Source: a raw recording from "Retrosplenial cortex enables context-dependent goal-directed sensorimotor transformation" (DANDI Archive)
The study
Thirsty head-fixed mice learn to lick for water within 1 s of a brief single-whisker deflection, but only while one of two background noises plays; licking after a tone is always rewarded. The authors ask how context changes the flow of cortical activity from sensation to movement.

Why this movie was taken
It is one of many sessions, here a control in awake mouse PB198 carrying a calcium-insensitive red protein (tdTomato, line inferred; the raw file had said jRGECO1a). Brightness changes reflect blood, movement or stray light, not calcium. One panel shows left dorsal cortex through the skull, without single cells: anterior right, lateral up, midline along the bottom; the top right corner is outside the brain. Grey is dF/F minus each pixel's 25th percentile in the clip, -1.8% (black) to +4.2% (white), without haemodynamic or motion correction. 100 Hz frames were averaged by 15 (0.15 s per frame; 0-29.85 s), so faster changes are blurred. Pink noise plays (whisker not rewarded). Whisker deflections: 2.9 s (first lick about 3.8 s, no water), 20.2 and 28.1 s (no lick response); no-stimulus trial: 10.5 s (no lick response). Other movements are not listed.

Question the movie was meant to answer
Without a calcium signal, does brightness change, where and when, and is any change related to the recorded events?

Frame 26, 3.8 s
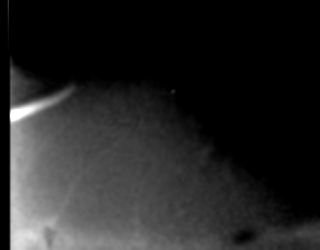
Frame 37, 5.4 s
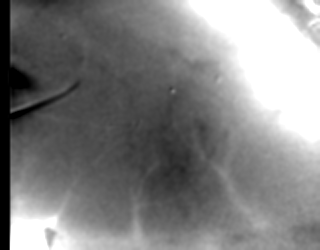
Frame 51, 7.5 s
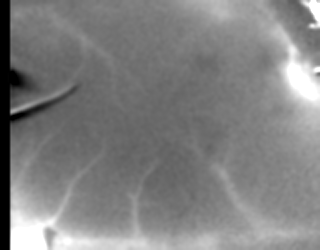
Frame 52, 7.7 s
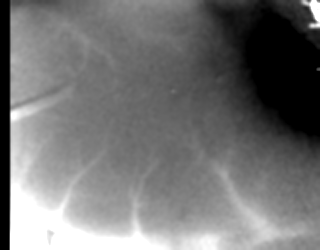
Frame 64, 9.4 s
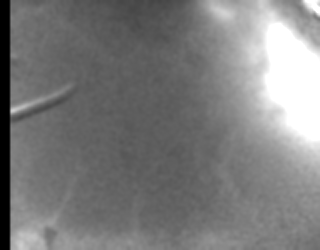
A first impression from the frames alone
A slow, focal darkening follows the false-alarm lick without any calcium sensor. Frames: a diffuse dark patch emerges at about 4.2 s, 1.3 s after the deflection. By about 5.4 s it is about 1 percentage point darker than its surroundings, and it is still faintly visible at 8.4-8.7 s. It outlasts several margin swings. It also outlasts the 7.7 s reset of the posterolateral border, so neither stray light nor one held brain position easily explains it. Established: added haemoglobin absorbs excitation and emission, and blood volume rises in limb cortex during running. Inference: movement- or lick-driven hyperaemia in sensorimotor cortex, which a calcium-indicator session could misread as late suppression. It was seen once.

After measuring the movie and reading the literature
Mid-cortex dims after licking, probably from blood
In two mice whose brain glow cannot report nerve activity, a patch of cortex near the expected paw area dimmed for a few seconds after all three licking trials examined, while nearby veins brightened, probably because more blood arrived after the animal moved.

Three key tests cannot be run here: no haemoglobin reflectance, no raw images to register, and no record of limb movement. The blood explanation is therefore inferred, and one control came out against a clean reading: the three licked trials are also the three longest movement disturbances.

When a thirsty mouse licks it may also brace and shift its paws. Active cortex receives more blood a second or two later, and haemoglobin absorbs the light used for red proteins. A tdTomato mouse, with no calcium signal, could show this as local dimming.

The dimming is there. Relative to a surface fitted around it, a patch between two draining veins falls from zero to -0.42 points by 4.8 s and about -0.74 by 5.6 s, then fades over several seconds; the later clip varies by 0.07. It survives changes of ring size and masking of veins. It is shallower than first reported, and after 6 s dark only relative to brighter surroundings. About half of what remained vanished with the posture reset at 7.7 s.

It followed 3 of 3 licked trials in two mice and 0 of 9 listed no-lick trials. Smaller dips (-0.20 to -0.24) occurred without recorded licks in PB198b and PB195, so licking is not shown to be necessary.

Is it movement? Six of seven usable no-lick border disturbances gave no dip, and the patch outlasted a speck that marks displacement. But those disturbances were shorter, and regression on border brightness over the whole clip removed at least two thirds of the effect, whereas regression fitted outside the event left -0.59 in the main movie and about -0.3 in PB197. I put movement alone at about 25%.

Veins brightened alongside in each licked trial, peaking zero to about one second later. Dark tissue with bright draining veins fits fresh blood flowing in, because deoxygenated blood absorbs more at 563 nm, but veins and patch are not independent measurements. By the paper's own coordinates forepaw cortex lies about 0.45 mm from the main-movie patch, and tongue and jaw cortex about 2 mm. That favours limb or body movement as driver, untested.

The biology is known. Running raises blood volume in limb somatosensory cortex (PMC6893036), fidgeting drives cortical blood signals (PMC8802326), and tdTomato mice in a related whisker-lick task showed delayed negative signals elsewhere (PMC8285666). The source paper has tdTomato controls but does not describe this in the passages read. What remains is one more example, three licked trials in two mice, of a recognised caution.

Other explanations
1. Displacement, defocus or shading as main cause (about 25%; certainly contributes). For: the licked trials have the longest border disturbances; whole-clip regression removes two thirds or more (main -0.20; PB197 -0.09, -0.15; PB198b -0.05); contrast halves at the 7.7 s reset; the left-edge line stays shifted until about 7.6 s. Against: of six no-lick border-darkening episodes whose windows do not overlap a licked trial or its recovery, five gave changes of -0.03 to +0.08 despite similar depth (main 13.65 and 26.7 s; PB198b 1.2, 4.8, 9.45 s; PB195 17.85 s makes six; only PB198b 18.75 s, a seventh, gave -0.20) - that is, 6 of 7 without a dip; the speck marker fades from 3.6 to 0.5 while the patch is -0.43. The 1.05 s (-0.22) and 7.65 s (+0.33) main episodes overlap the licked trial or its recovery and are not counted.
2. Lick-specific orofacial hyperaemia (about 25%, inside the blood account). For: 3 of 3 licked trials; no body recording. Against: about 2 mm from the given tongue/jaw S1 position; smaller dips without recorded licks.
3. Bright veins in the ring making the core look dark. Contributes: masking veins cuts the effect by 9-14% in main and 24-32% in PB197, but does not abolish it.
4. Breathing or oxygenation alone (about 5%): explains bright veins, not a focal dark patch.
5. Calcium (<2%): tdTomato is no sensor; the line itself is inferred in the record.

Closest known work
Nearest: PMC6893036 (passages opened): in head-fixed mice, locomotion lowers 530 nm reflectance (blood volume up) in forelimb/hindlimb somatosensory cortex but not frontal cortex. Same: sign, approximate area, seconds-long scale. Differs: running and reflectance instead of a licking task and tdTomato.
PMC8285666 (passages opened): whisker-lick task with tdTomato controls; negative intrinsic signals about 1 s after stimulus in visual cortex and positive ones in midline/frontal regions. A mid-cortical post-lick dimming was not in the passages read.
PMC12119086 (passages opened): spatially heterogeneous GFP haemodynamic signals with behaviour.
PMC11931294 (passages opened): locomotion first lowers haemoglobin in large draining veins. Resembles the bright veins, but here they peak with or after the patch.
PMC8802326 (passages opened): fidgeting drives cortical blood signals.
PMC9010417 (not opened): locomotion and evoked haemodynamics.
Left as new: only the setting, an example in this task and fluorophore, in 3 licked trials of two mice.

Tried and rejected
COULD PROCESSING MAKE IT? Subtracting each pixel's 25th percentile is a fixed offset and cannot create a transient, but zero is arbitrary. Averaging 15 frames blurs up to 0.15 s, far less than the effect, yet can turn fast motion into smooth defocus. The patch core was not clipped (about -1.1 against a -1.8 limit); much of the margin was. No splice in the main movie. Excerpts were chosen from long sessions, so 3 of 3 is no rate. Without motion correction, movement can shape it.
REJECTED OR WEAK: raw regional means (shading). Grid scan: the patch region is the most negative in the main movie at 5.1-6.6 s, but at 6.6-7.5 s and in PB197 edge sites are equally or more negative. A PB197 posterior site also dips, -0.64 during movement. PB197 trial-one centroid landed at an edge (244,188) and was disregarded. Vein-patch correlation is -0.80 to -0.94 at zero lag in PB197 and PB195, partly geometry and movement, so it is not independent proof. Vein high-pass also rises at 3.4 s in the main movie, before the patch, probably movement. No search result described the exact pattern.

